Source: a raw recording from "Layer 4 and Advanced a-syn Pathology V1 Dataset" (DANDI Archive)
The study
Alpha-synuclein preformed fibrils, which seed Lewy-like aggregates, were injected into mouse primary visual cortex (V1). Neuronal calcium was then imaged in vivo, in layer 4 at 3-6 months and, in another mouse line, at an advanced stage of pathology. The file does not say whether this mouse received fibrils or was a control.

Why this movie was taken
It is one of many recordings collected to follow V1 activity after injection. This is a visual stimulation run (labelled DG, read as drifting gratings) at 5 months in a live Scnn1a-Cre:GCaMP8s mouse; stimulus times are not stored. Two-photon imaging shows GCaMP8s, targeted mainly to layer 4 excitatory neurons; it brightens when they fire and does not label aggregates. Left: fluorescence, fixed contrast. Right: dF/F in the same field against each pixel's 30th percentile in this clip, black 0% to white +101%; fine speckle is noise and embossed edges are tissue motion. The clip covers 0-59.6 s in 150 frames, 0.4 s apart, each averaging 4 raw frames (10 Hz; raw frames 71-670 of 1500). Frames were rigidly aligned and smoothed; bleaching was not corrected. Scale is not recorded; orientation may be rotated or mirrored. The excerpt was not chosen for its content and may be uneventful.

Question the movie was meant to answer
Which cells in this V1 field, if any, change in calcium signal during the run, when, and how are any changes distributed across cells and time?

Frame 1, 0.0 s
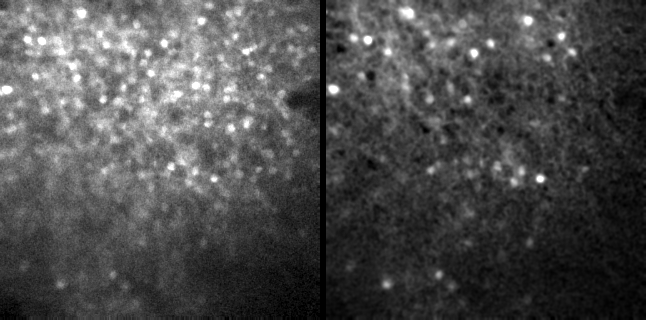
This is a network of mainly layer 4 excitatory neurons in mouse V1, the layer that receives much of the visual thalamus's input and passes it on to the superficial layers. When such a neuron fires, calcium enters through voltage-gated channels and binds GCaMP8s, which brightens quickly and decays more slowly, so each 0.4 s frame reports recent spiking rather than single spikes. Mouse V1 neurons tuned to different orientations are known to be intermixed, so a grating should recruit a scattered subset. The run asks which cells respond and when; whether seeded alpha-synuclein alters this cannot be judged here, since treatment is unknown.

At the start the network is already sparsely active. Roughly a dozen or two somata stand well above their own baselines, dispersed among many quiet neighbours, with a loose group toward the edge of the densely labelled region and a few in the dim tissue beyond. Several somata with bright raw fluorescence show little dF/F, so their brightness probably reflects indicator level or steady calcium. The neuropil between cells is mildly raised, perhaps from shared axonal and dendritic activity or from not-yet-bleached indicator. A dark gap at one margin is probably a blood vessel. Without stimulus times, these cells could be grating-driven or spontaneously active.

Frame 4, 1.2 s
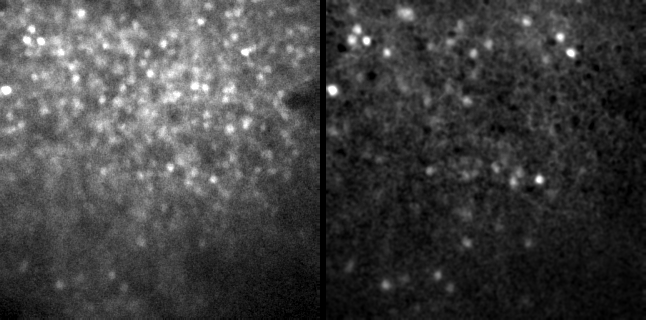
The active set is turning over cell by cell, while shared activity in the neuropil probably subsides. One neuron beside the bright pair at the densely labelled edge has switched on: it was near baseline at the start, was strongly raised by 0.4 s, and is still as high at 1.2 s. Because GCaMP8s loses half its signal in roughly 0.14 s after a visual stimulus ends (PMC10060165), a plateau this long suggests continued firing rather than one short burst. A second soma, near the opposite side, climbs over the same 0.4 s and also stays high.

Meanwhile several initially active neurons fade gradually, so their firing probably tapers off rather than stopping at once. A few others hold their signal, so the decline is not uniform across cells. The neuropil also falls within about a second. Because recording began about 7 s before this clip, that drop looks more like waning axonal and dendritic activity than the early bleaching I suggested, though slight tissue motion could contribute. The mixed timing fits neurons with different drive, but cannot separate grating responses from spontaneous firing.

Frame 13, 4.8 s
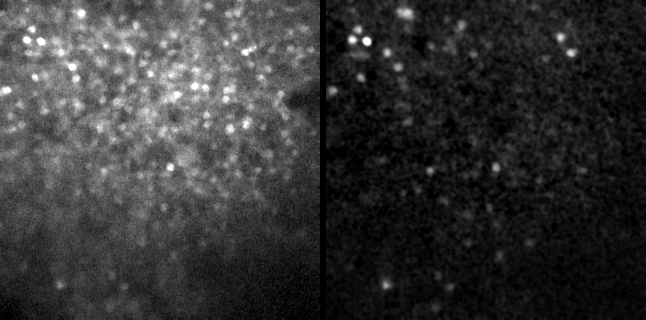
Neighbouring neurons are being recruited one after another while earlier responders slow their firing. Near the persistently bright pair, one soma jumps from near baseline to strongly raised between 1.6 and 2.0 s and declines only slowly after 3.6 s. Its neighbour brightens again by 3.2 s, and another soma switches on at 3.6 s, holds through 4.4 s and is fading by 4.8 s. These staggered responses suggest separate bursts or trains of spikes; proximity alone does not show that the cells excite one another. The bright pair and the soma beside it that switched on at 0.4 s stay high, probably through repeated firing. The strong soma at the field's edge fades over several seconds, and one at the border of the dim tissue returns almost to baseline, as expected when spiking tapers off.

The neuropil decline I noted earlier was only temporary: it rises again at 1.6 s, most clearly around this cluster, and stays patchily raised until 4.0 s before falling by 4.8 s. That probably reflects a wave of shared axonal and dendritic activity, though tissue motion contributes to the texture at 3.2 and 4.0 s.

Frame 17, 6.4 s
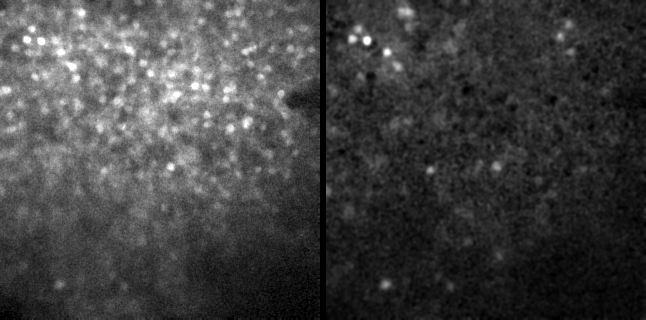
Shared activity is rising again across the densely labelled tissue while individual neurons go their own ways. The neuropil is lowest near 5.2 s, then climbs from 5.6 to 6.4 s, more widely than in the earlier wave that centred on the cluster. This probably reflects renewed axonal and dendritic activity. However, several soma-sized spots drop below baseline as it rises, so a small focus shift may contribute.

Against this background, one soma next to the persistent pair brightens by 6.4 s and another, deeper in the labelled region, recovers after dimming until about 5.6 s; both have probably fired again. The soma at the field's edge and one below the pair keep fading, as does a separate duo on the opposite side, consistent with calcium clearance after spiking slows. The brighter member of the pair stays high. Two neuropil rises within about 5 s could follow gratings or spontaneous network fluctuations; stimulus times would be needed to tell.

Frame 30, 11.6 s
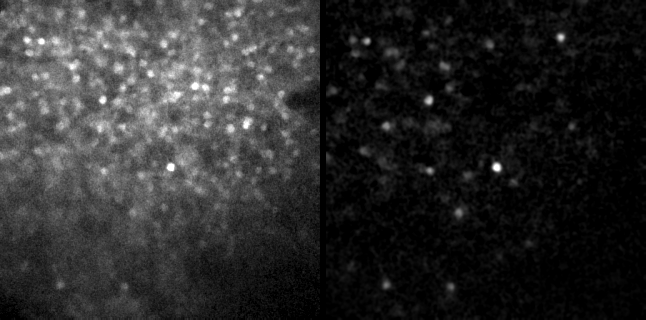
The clearest event is a broad, nearly synchronous recruitment at 10.8 s: about ten dispersed layer 4 neurons rise together above their own surroundings and most stay raised at 11.2-11.6 s. The two strongest lie in the labelled tissue; one holds its level, while the other has lost nearly half by 11.6 s, so their bursts differ in length. Shared drive is likely, whether from a grating or a spontaneous event.

Before it, firing had moved from the cluster around the persistent pair to scattered neurons. The neuron deeper in the labelled region, whose recovery had just begun, surges by 6.8-7.2 s and remains strongly raised to 11.6 s, which suggests sustained or repeated spiking. Others respond more briefly: one near the pair is high at 8.0 s and nearly gone by 10.4 s, and a more central neuron peaks near 8.8 s. One of the previously fading duo fires again by 10.0 s.

The neuropil stays raised until 11.2 s, then falls sharply at 11.6 s while somata stay equally sharp and bright. Shared axonal and dendritic activity has probably subsided, which focus loss would not explain. A grating ending or a spontaneous lull could account for it.

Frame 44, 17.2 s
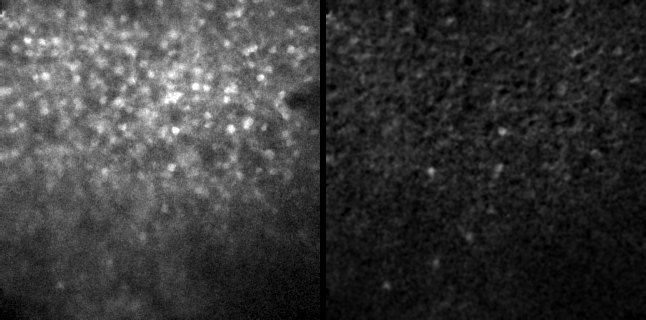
The network moves into a quieter phase: most of the neurons active at 11.6 s clear their calcium over 2-3 s, and only a few new ones are recruited. The strongest responder, near the border with the dim tissue, falls steeply by 14.4 s, recovers most of its signal at 15.2 s and weakens again, which suggests another short spike burst. A neighbour along the same border stays raised throughout, so it probably keeps firing.

New recruitment is sparse. A soma in the dim tissue appears by 13.6 s, peaks near 14.4 s and fades; another there switches on at 15.6 s. A few somata toward the outer edge of the labelled tissue come up together at about 15.2 s, and a central neuron strengthens between 16.4 and 17.2 s.

The background falls by about a fifth between 11.2 and 12.0 s, then swings up at 13.6, 15.2 and 17.2 s and down between. The dim tissue follows in proportion to its own brightness, yet stable somata keep their contrast and sharpness. Fading and returning neuropil activity fits this better than a loss of light or focus. The lull could follow the end of a stimulus or be spontaneous.

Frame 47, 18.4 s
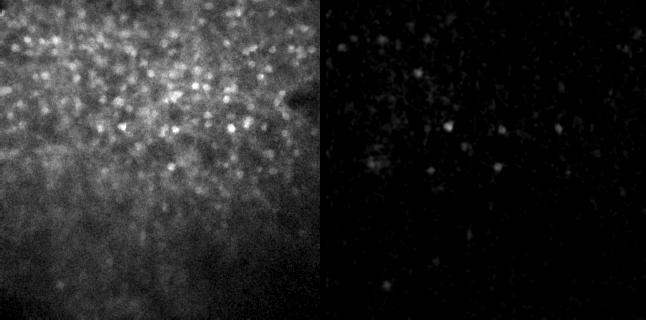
A small, dispersed group of layer 4 neurons is recruited almost together, in contrast to the sparser recruitment just before. Between 17.2 and 17.6 s a soma in the central labelled tissue jumps from near baseline to the strongest signal in the field. Others scattered around it rise in the same step, including the strongest responder of the previous interval, which fires again, and some weaker ones follow near the far corner by 18.0 s. Such near-synchrony suggests shared drive, from a grating onset or a spontaneous network event. A diffuse patch larger than a soma rises with them, probably a local tangle of active dendrites and axons or out-of-focus cells.

The leading soma stays high to 18.4 s, while its nearest newly active neighbour is already fading, so their bursts probably differ in length. The border neuron that had stayed raised and two in the dim tissue continue to clear calcium.

The background falls by about 13% at 18.4 s, in the labelled and dim tissue alike, while stable somata stay sharp and lose only about 2% of their contrast. Neither defocus nor dimmer illumination would do this, so shared neuropil activity has probably dropped. In layer 2/3 of mouse V1, neuropil follows gratings more reliably than single cells do (PMC5519560).

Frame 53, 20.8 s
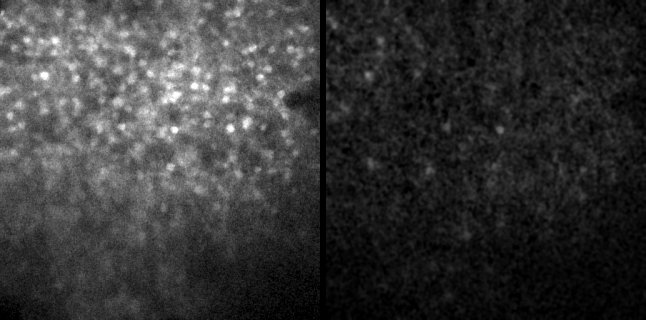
The group recruited together at 17.6 s winds down at different rates, while a few other neurons fire in turn. The leading soma dims gradually from 18.4 s and is weak by 20.8 s. Because that is slow for GCaMP8s after a single burst, its firing probably tapers off rather than stopping at once. A neighbour to one side holds its signal throughout and now outlasts it. The border soma that had been clearing calcium on the other side doubles its signal at 19.6 s, then fades, so it has probably fired again. Near the far corner one soma is raised by 20.0 s, and another climbs gradually from 19.6 to 20.8 s. The neuron deep in the dim tissue fades to almost nothing.

The diffuse patch fades by 19.2 s, then returns with a compact, soma-sized core, so it probably includes at least one neuron, not just neuropil.

The background rises field-wide at 19.6-20.0 s, dips, and rises again at 20.8 s. Some embossed texture shows slight tissue movement, but somata stay equally sharp and their contrast barely changes, so renewed neuropil activity is the likelier cause.

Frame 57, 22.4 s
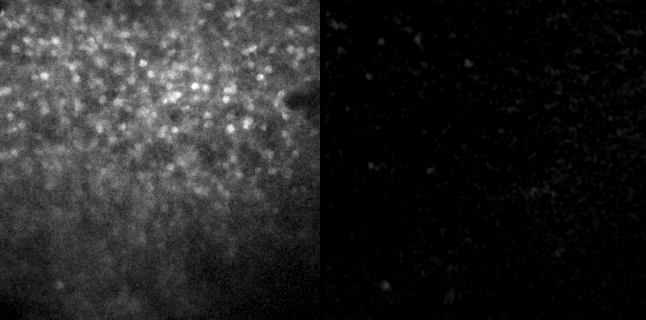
Most of the group recruited at 17.6 s has now finished responding, and the network settles into sparse activity carried by a few separate neurons. The neighbour that outlasted the leading soma fades from 21.2 s and is almost at baseline by 22.4 s, as expected when its firing stops and calcium is cleared. The border soma level with the diffuse patch has another small peak at 21.2 s and then declines, while the two near the far corner dim more slowly.

New activity is scattered. A soma near that corner, with an elongated extension that may be a dendrite or a second cell, rises by 21.6 s and persists. The neuron deep in the dim tissue recovers by 22.0 s, and one in the labelled tissue, silent before, starts to rise at 21.6 s and stands out by 22.4 s. Both remain visible as the background falls, so they have probably fired.

That fall, about 14% in the labelled tissue and 13% in the dim tissue, leaves the contrast of stable somata nearly unchanged. It comes 4.0 s after the fall at 18.4 s, which itself came 4.0 s after one at 14.4 s. Neuropil activity may therefore be following a regular external cycle, such as a grating sequence, though three falls are few.

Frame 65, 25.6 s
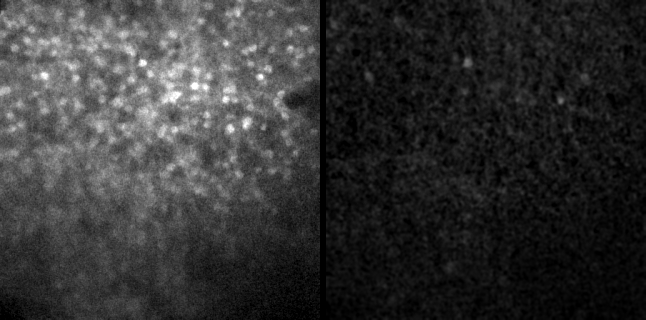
The network passes through its quietest stretch so far, then a few neurons that were recently active fire again. By 23.6 s almost every soma sits near its own baseline. The neuron in the dim tissue is the last clear holdout, and it fades by 24.4 s as calcium is cleared.

Renewed firing starts with one soma on the side away from the vessel, which brightens at 24.0 s, peaks near 24.4 s and then decays, as a short spike burst would. Between 25.2 and 25.6 s the labelled-tissue neuron that stood out at 22.4 s lights up again, having been lost by 23.6 s. Its two onsets, at 21.6 and 25.6 s, are 4.0 s apart, the same interval as the recent falls in neuropil. A second soma nearer the vessel, faintly raised at 25.2 s, strengthens in the same step. Such repeat recruitment suggests recurring drive, possibly a repeating stimulus, though two onsets could coincide with the rhythm by chance.

The background rises field-wide at 25.6 s while stable somata keep their sharpness and contrast, so a focus shift is unlikely and shared neuropil activity probably contributes; the compact somatic increases exceed it.

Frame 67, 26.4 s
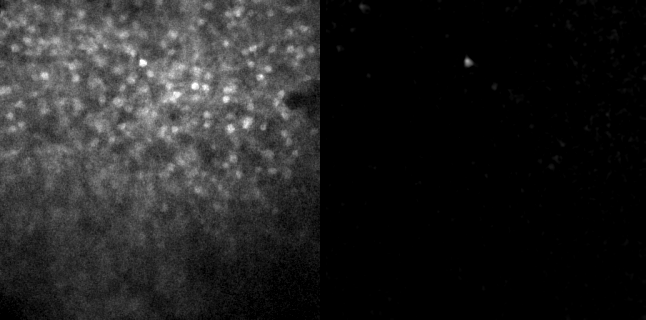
Firing narrows to essentially one neuron. The labelled-tissue neuron that lit up again at 25.6 s keeps gaining calcium through 26.0 s and stands alone as the strongest signal by 26.4 s. Its GCaMP8s signal climbs over about 0.8 s, slower than the indicator's own rise, so the cell is probably firing a train of spikes rather than one brief burst. By 26.4 s its signal tapers to a point, perhaps because calcium also fills a proximal dendrite, although slight tissue movement could distort the outline.

The soma nearer the vessel does the opposite: it is already dimmer by 26.0 s and lost by 26.4 s, as a short burst would be. A small neighbour of the leading neuron emerges faintly at 26.0 s and is still detectable at 26.4 s.

The background falls by about 12% at 26.4 s, dim tissue included, while somata stay sharp and stable ones keep their contrast. This is the fourth such fall at 4.0 s spacing, after 14.4, 18.4 and 22.4 s. So regular a change confined to the diffuse signal suggests that the neuropil is following a timed stimulus; the stimulus times needed to confirm it are not stored. The lower background may hide weakly active cells, but the leading neuron holds its signal through it.

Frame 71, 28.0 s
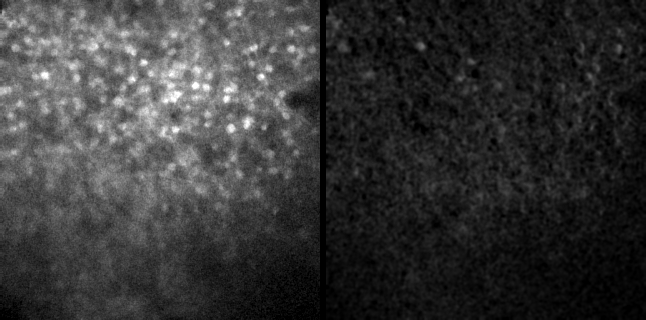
The neuron that had been firing almost alone stops or slows, and activity passes to a few weaker cells around it. Its GCaMP8s signal falls steadily from 26.4 s and is only a faint remnant by 28.0 s, a decline over about 1.6 s that fits calcium clearance with firing tapering off. The tapered outline I tentatively called a dendrite is gone by 27.2 s, while the soma is still clear, so that reading remains unproven. Its small neighbour also fades by 27.2 s.

A different soma close to the leader appears at 27.2 s and stays weakly raised. Another, farther from the vessel, emerges at 27.6 s and is the clearest signal by 28.0 s, suggesting a modest new burst. One near the vessel-side margin also brightens slightly from 27.2 s.

The background jumps field-wide by more than a tenth at 28.0 s. The slight sideways shift of the tissue began earlier, at 27.2 s, without any such jump, and somata keep their contrast, so renewed shared neuropil activity is the better explanation.

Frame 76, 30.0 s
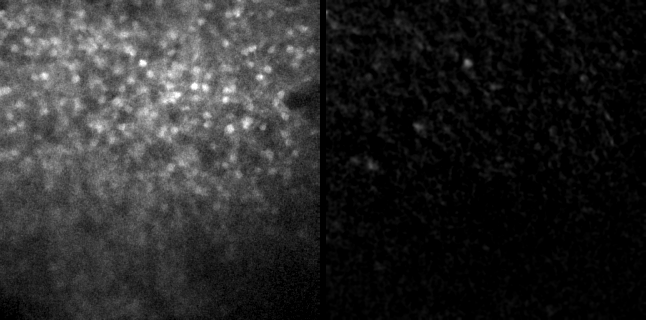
The neuron that fired almost alone at 26.4 s fires again after another short lull. Between 29.2 and 29.6 s it rises sharply, becoming the strongest signal and visibly brighter in raw fluorescence. This is its third onset at 4.0 s intervals, after 21.6 and 25.6 s, matching the spacing of the recent falls in neuropil. Such regular timing makes drive from a repeating stimulus likely for this cell, although stimulus times are not available.

Two other somata rise at about the same time, one deeper in the labelled tissue and one near the border with the dim tissue, but more weakly; the border soma was already faintly raised. All three persist at 30.0 s, so this is more than single-frame noise. It is a much smaller event than the one at 17.6 s, and three cells could coincide by chance.

Before this, the clearest soma at 28.0 s fades, while another peaks at 28.4 s and decays to near baseline by 30.0 s, as a short burst would. The background falls gradually field-wide after 28.4 s, with motion texture, so weak activity may be hidden.

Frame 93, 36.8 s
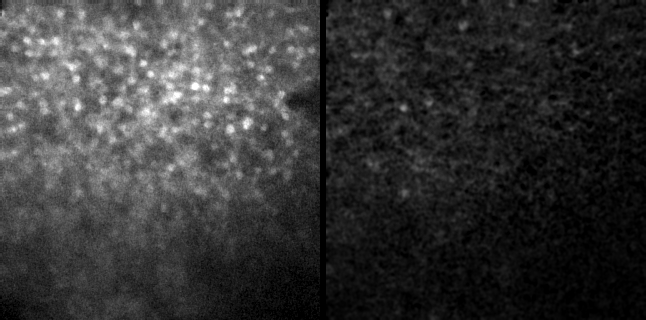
Firing passes through a chain of separate neurons, mostly on the side of the labelled tissue away from the vessel. Of the three active at 29.6 s, the strongest leaves only a trace by 31.2 s, with a weak return at 33.6-34.0 s, and the second is lost. The border soma is indistinct at 32.4 s but reappears by 33.6 s and is faint at 36.8 s. Any shared drive therefore did not produce equally long responses, and this cell probably fired in repeated bursts.

Two neighbours, weakly raised at 31.2 s, strengthen by 32.4 s and then decline at different rates. Another soma beyond them stands out at 33.6 s, and a more central one switches on at 34.0 s and persists through 36.8 s, suggesting sustained or repeated spiking. Near the outer edge, a soma becomes the field's strongest signal at 35.2-35.6 s, clearly brighter in raw fluorescence. It has lost more than half of that by 36.8 s, as expected after a brief burst.

The background falls again at 34.4 s, 8 s after the fall at 26.4 s, then climbs to 36.8 s while stable somata keep their contrast, so the edge soma's decline is a real loss of calcium. The staggered order fits individual drive better than one common event, without identifying its source.

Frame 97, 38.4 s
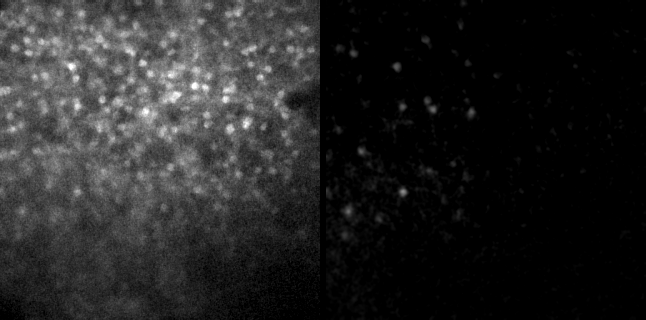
A larger dispersed group of layer 4 neurons is recruited almost together, the broadest such event since 10.8 s. Between 36.8 and 37.2 s, about ten somata rise sharply on the side away from the vessel, and some visibly brighten in raw fluorescence. The field is slightly crisper afterward, but most neighbouring somata do not join, so selective spiking is the better explanation. A soma near the border with the dim tissue, different from the border soma of 29.6 s, was already faintly raised and now fires harder; the central one raised since 34.0 s carries on. Shared drive is likely, whether from a grating or a spontaneous event.

The responses then diverge: the soma at the outer edge loses more than half its signal by 38.4 s, while this border soma holds up better. Others join late, including one at 37.6-38.0 s and another close to the dim tissue by 38.4 s, so recruitment outlasts the initial step. The background falls by about 15% at 38.4 s, again in step with the 4 s spacing of earlier falls. Stable somata lose only about 2% of their contrast, so shared neuropil activity has probably dropped; faint mesh-like signal remains near the border, possibly active neuropil.

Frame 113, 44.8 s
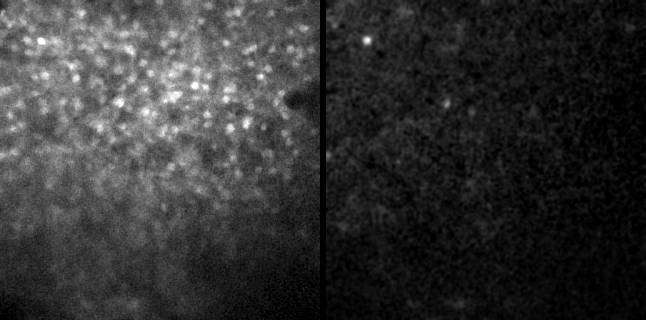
The neurons recruited together at 37.2 s finish responding, leaving the network nearly silent until one of the earliest leaders fires again. Most of that group loses its signal by 40.4-41.6 s, including the border soma that had held up well, as expected when spiking slows and calcium is cleared. The decline is uneven: one soma on the side away from the vessel remains the clearest signal at 40.4 s, so it probably fires longer or again. A soma near the vessel switches on at 39.2 s, stands out at 39.6 s and fades by 40.4 s, suggesting a brief, separate burst. A neuron deep in the dim tissue becomes weakly raised from 40.4 s. By 42.8 s little else remains.

Between 43.6 and 44.8 s, the brighter member of the pair that led the first 12 s, quiet since about 16 s, jumps from barely detectable to the field's strongest signal. It brightens clearly in raw fluorescence too, so a strong burst is likely. Its partner rises only slightly at most. A second, more central soma joins more weakly. The field-wide background rises with them while stable somata keep their contrast, so shared neuropil activity probably returns as well.

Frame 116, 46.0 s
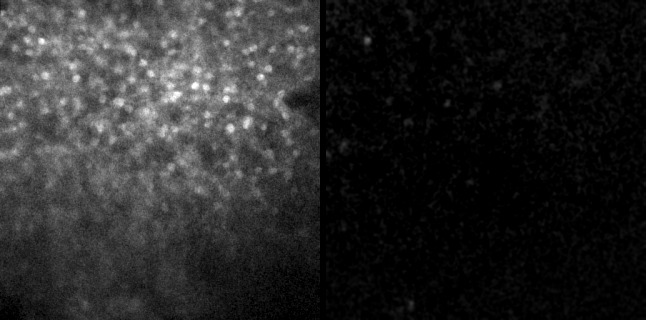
The neuron that fired strongly at 44.8 s winds down, and no comparably strong response replaces it. Above its surroundings, its GCaMP8s signal falls fairly steadily by about a third up to 46.0 s, and it dims in raw fluorescence too, yet it is still the clearest soma. GCaMP8s loses half its signal in a fraction of a second after firing stops (PMC10060165), so a decline this slow suggests firing that tapers off, not a burst that simply ended. The more central soma that joined it also weakens but remains detectable.

A few neurons add only weak activity. One central soma and another nearer the dim tissue emerge at 45.2 s and fade over the next 0.8 s, as small, brief bursts would. A diffuse patch toward the outer edge persists from 45.2 s, probably active neuropil or out-of-focus cells. The neuron deep in the dim tissue, weakly raised since 40.4 s, begins to strengthen at 46.0 s, so it is probably a continuing response. Faint spots nearer the vessel are too new to call responses.

The background falls field-wide as well, which makes the fading look steeper than it is, and weakly active cells may be hidden.

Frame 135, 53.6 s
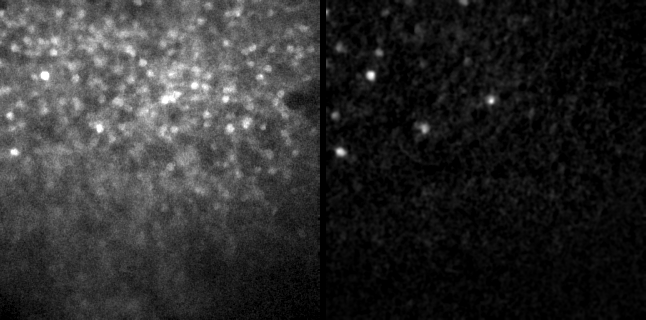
Another dispersed group of layer 4 neurons is recruited after a near-silent stretch, in the strongest shared event since 37.2 s. Between 51.2 and 52.4 s, mostly in the last two steps, at least half a dozen somata on the side away from the vessel brighten, several of them clearly in raw fluorescence too. The background also rises, but most neighbours do not join, so selective spiking from shared drive is likely; a grating or a spontaneous event could supply it.

At least two members, the strongest soma and a central one, match places weakly active at 48.4 s, so they probably fire again. The neuron that led at 44.8 s fades to near baseline by 50.0 s and does not join. Responses then diverge by 53.6 s: the strongest holds, one near the dim tissue strengthens, a nearby one fades, and a more central neuron joins late.

The neuron deep in the dim tissue strengthens to a peak near 46.8-48.4 s and weakens to a trace by 52.4 s, a slow, independent response. The background falls by about 11% at 50.4 s, in step with the earlier 4 s rhythm, while stable somata keep their contrast, so the near-silence includes a drop in neuropil activity.

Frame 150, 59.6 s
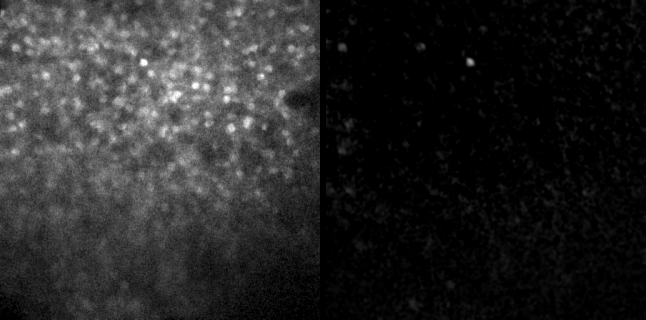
The neurons recruited together by 52.4 s wind down at different rates, and firing passes to the same labelled-tissue neuron that fired almost alone at 26.4 s. The central late joiner is nearly lost by 54.4 s, as a short burst would be, and the strongest soma dims over about 2 s. The soma near the dim tissue fades most slowly, with a small recovery at 56.4 s, reaching only a trace by 59.6 s, so it probably fires again.

The returning neuron, faint at 53.6 s, rises by 54.4 s, weakens, then climbs from 57.6 s to become the strongest signal at 58.4 s, brightening in raw fluorescence too. Its onsets at 53.6 and 57.6 s fall at the same point of a 4.0 s cycle as those at 21.6, 25.6, 29.6 and 33.6 s, which makes a repeating stimulus the likely drive for this cell. Two central somata appear weakly at 56.4 s and fade by 59.6 s; another near the outer edge peaks at 58.4 s.

The background falls again at 54.4 and 58.4 s, keeping the 4 s rhythm. Across the clip, activity is sparse and dispersed, and group events come at uneven points of that rhythm. So neuropil and one neuron look stimulus-timed, while most other responses cannot be separated from spontaneous firing.

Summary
Layer 4 excitatory neurons in V1 receive much of the visual thalamus's input. When they spike, calcium enters and GCaMP8s brightens, then dims as calcium is cleared. Over the minute, a small, changing subset of a densely labelled population fired while most neighbours stayed near baseline. Activity was highest at the start, with about two dozen clearly active somata and raised signal between them (0 s). It continued as staggered bursts to a broad recruitment at 10.8 s, then thinned by 17.2 s. Dispersed groups were recruited almost together at 10.8 s (the largest), 17.6 and 37.2 s and between 51.2 and 52.4 s, with a weak trio at 29.6 s; quiet stretches included 23.6-24.4, 42.8 and 50.8 s. Between groups, single neurons dominated, as at 26.4, 44.8 and 58.4 s, and two of these leaders had been active before. Members of a group dimmed at different rates, so shared drive, if present, probably produced bursts of different length. Beneath this, the neuropil rose and fell on a 4 s rhythm. The slower decline in dF/F over the clip remains a mixed measure, because bleaching can add to waning activity.

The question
The movie answers this partly. It clearly shows that scattered somata change, and when: many at 0 and 10.8 s, few at 17.2 and 25.6 s, a dispersed group still fading at 38.4 s, and essentially one strong neuron at 59.6 s. Responders are intermixed with quiet cells. The groups at 37.2 and 52.4 s lie mainly away from the vessel, whereas at 0 s active cells span more of the field. Some events are individual and others nearly synchronous. The 4 s neuropil rhythm, and one neuron locked to it, are probably driven by the stimulus. The group events fall at different points of the cycle, and onsets pooled across cells show no preferred point, so without stimulus times I cannot call those grating responses. Treatment is unknown, so nothing follows about alpha-synuclein.

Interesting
First, the same neuron fires at 21.6, 25.6, 29.6, 33.6, 53.6 and 57.6 s, each onset at the same point of a 4.0 s cycle; only one smaller rise, near 36 s, departs from it. I am confident of its identity and timing, and fairly confident that a timed stimulus drives it. Why it skips other cycles is unknown; it may prefer some grating directions. Traces from all 1500 frames, aligned to grating direction, would test this.

Second, the background falls at 14.4, 18.4, 22.4, 26.4, 34.4, 38.4, 42.4, 50.4, 54.4 and 58.4 s, and is weak or late in the cycles between. The clearer falls take away about 6-15% of the diffuse signal but only about 5% or less of the contrast of stable somata. The dim tissue and the vessel's shadow change in proportion to their brightness. That argues against display light reaching the detector, changing illumination or defocus, and for neuropil following the stimulus cycle. A 4 s rhythm also appears in most other clips compared, from this mouse and others. In layer 2/3 of mouse V1, neuropil responds to gratings more reliably than neighbouring cells (PMC5519560), and layer 4 neuropil has been reported to respond to gratings too (PMC6971207). Stimulus logs would settle it.

Third, several somata stay bright in raw fluorescence from 0 to 59.6 s with little dF/F. They may express more indicator, hold high resting calcium or fire steadily. The pattern is clear, but its cause is not. Nuclear filling, a calcium-insensitive marker and targeted electrical recording would help.

